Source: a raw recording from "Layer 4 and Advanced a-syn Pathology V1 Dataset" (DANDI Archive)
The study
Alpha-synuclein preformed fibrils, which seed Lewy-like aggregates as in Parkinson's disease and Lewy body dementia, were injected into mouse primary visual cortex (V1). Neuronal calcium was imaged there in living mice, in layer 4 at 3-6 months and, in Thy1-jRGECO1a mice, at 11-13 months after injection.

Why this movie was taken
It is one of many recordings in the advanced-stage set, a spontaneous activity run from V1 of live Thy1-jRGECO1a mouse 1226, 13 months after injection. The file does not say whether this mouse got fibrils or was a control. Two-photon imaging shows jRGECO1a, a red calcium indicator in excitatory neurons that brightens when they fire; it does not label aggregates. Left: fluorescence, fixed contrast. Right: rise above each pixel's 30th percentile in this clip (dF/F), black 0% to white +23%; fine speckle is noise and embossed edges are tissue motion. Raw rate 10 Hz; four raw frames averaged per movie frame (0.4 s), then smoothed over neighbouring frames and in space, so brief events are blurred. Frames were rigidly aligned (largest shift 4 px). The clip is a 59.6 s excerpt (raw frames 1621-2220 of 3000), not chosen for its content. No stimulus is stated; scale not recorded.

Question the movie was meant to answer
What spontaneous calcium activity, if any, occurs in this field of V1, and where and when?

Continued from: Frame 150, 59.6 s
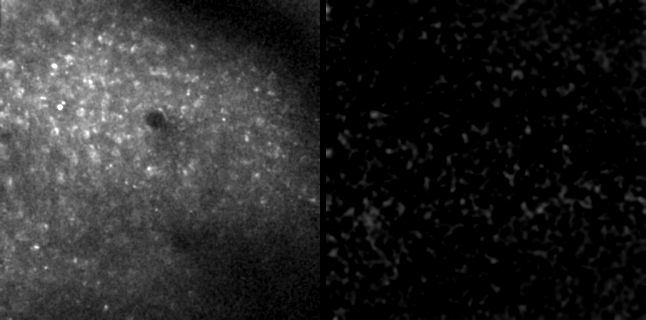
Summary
Excitatory neurons in V1 exchange recurrent and thalamic input through a dense neuropil. Firing and synaptic input admit calcium, which brightens jRGECO1a until pumps and buffers clear it.

At 0 s a middle band of neuropil sat about 5% above baseline and slipped slowly, partly following a dimming of 4-7% that ran through the whole clip. Four diffuse elevations followed, at roughly 5.5-12 s, 16-20 s, 26-29 s and 35-41 s. The first and fourth reached about 10-13%, the second and third about 5-6%. They covered tissue around and beyond the vessel and the soma-rich region; tissue toward the second dark region rose weakly in the first and fourth and hardly at all in the others. The order of fading varied. A smaller, narrower rise along the dark margin began near 42.5 s and faded by about 52 s. At 56.0 s one soma-sized body beyond the vessel brightened alone for about a second.

Shared synaptic input, perhaps tied to arousal, fits the diffuse changes, but compact spots sharpened with each of them, so changes of focus or of light reaching the plane probably contributed heavily.

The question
This movie answers the question partly. The best evidence for firing is one probable somatic transient at 55.6-56.4 s, in a quiet field, with the whole body brightening about 18% and no sign of displacement. It is still fading in the 56.4 s frame and absent at 59.6 s. No other brief soma-sized event stood clear of noise, whereas a recording of this mouse a month earlier contained dozens, so this field was sparse in visible firing, although brief or weak events could have been lost in averaging and noise.

The four diffuse elevations are weaker evidence. The 11.2 s frame shows one lingering in soma-rich tissue, and the 38.4 s frame shows another strongest beyond the vessel. Their build-up and decay suit shared calcium entry, but compact spots gained contrast about twice as much, in proportion, as the neuropil brightened. In the recording a month earlier, spots did not follow the neuropil in this way. Calcium alone would explain this only if many somata brightened together. The movie cannot link any of this to alpha-synuclein, because treatment is unknown and aggregates are unlabelled.

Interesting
First, the elevations began about 9-11 s apart, then a smaller one followed after 7-8 s and they stopped. They could follow slow arousal, movement or vessel-diameter fluctuations. In other mice, absorption by changing vessels alone alters two-photon fluorescence in V1 by about 1% on average at the start of running (PMC12119086), less than here. Confidence is low. The full 3000-frame recording, with pupil, running and vessel-diameter traces and a calcium-independent fluorophore, would test this.

Second, the one probable firing cell was seen outside any broad elevation, and no distinct somatic transient appeared within them. Subthreshold input or long-range axons could dominate the neuropil, or the elevations could be largely optical. Confidence is moderate that they are not simply waves of somatic firing. Motion-corrected somatic traces at the raw rate, with imaging of several depths, would help; comparing fibril and control mice would test relevance to disease.

Third, many compact spots stay bright through quiet periods. They could be lysosomal jRGECO1a, which is fluorescent but does not respond to calcium (PMC4846379), or, in an old animal, autofluorescent lipofuscin. I am fairly confident that most are not transiently active cells, but unsure of their identity. Spectral imaging, lysosomal staining and phosphorylated alpha-synuclein staining of the same tissue would distinguish these.

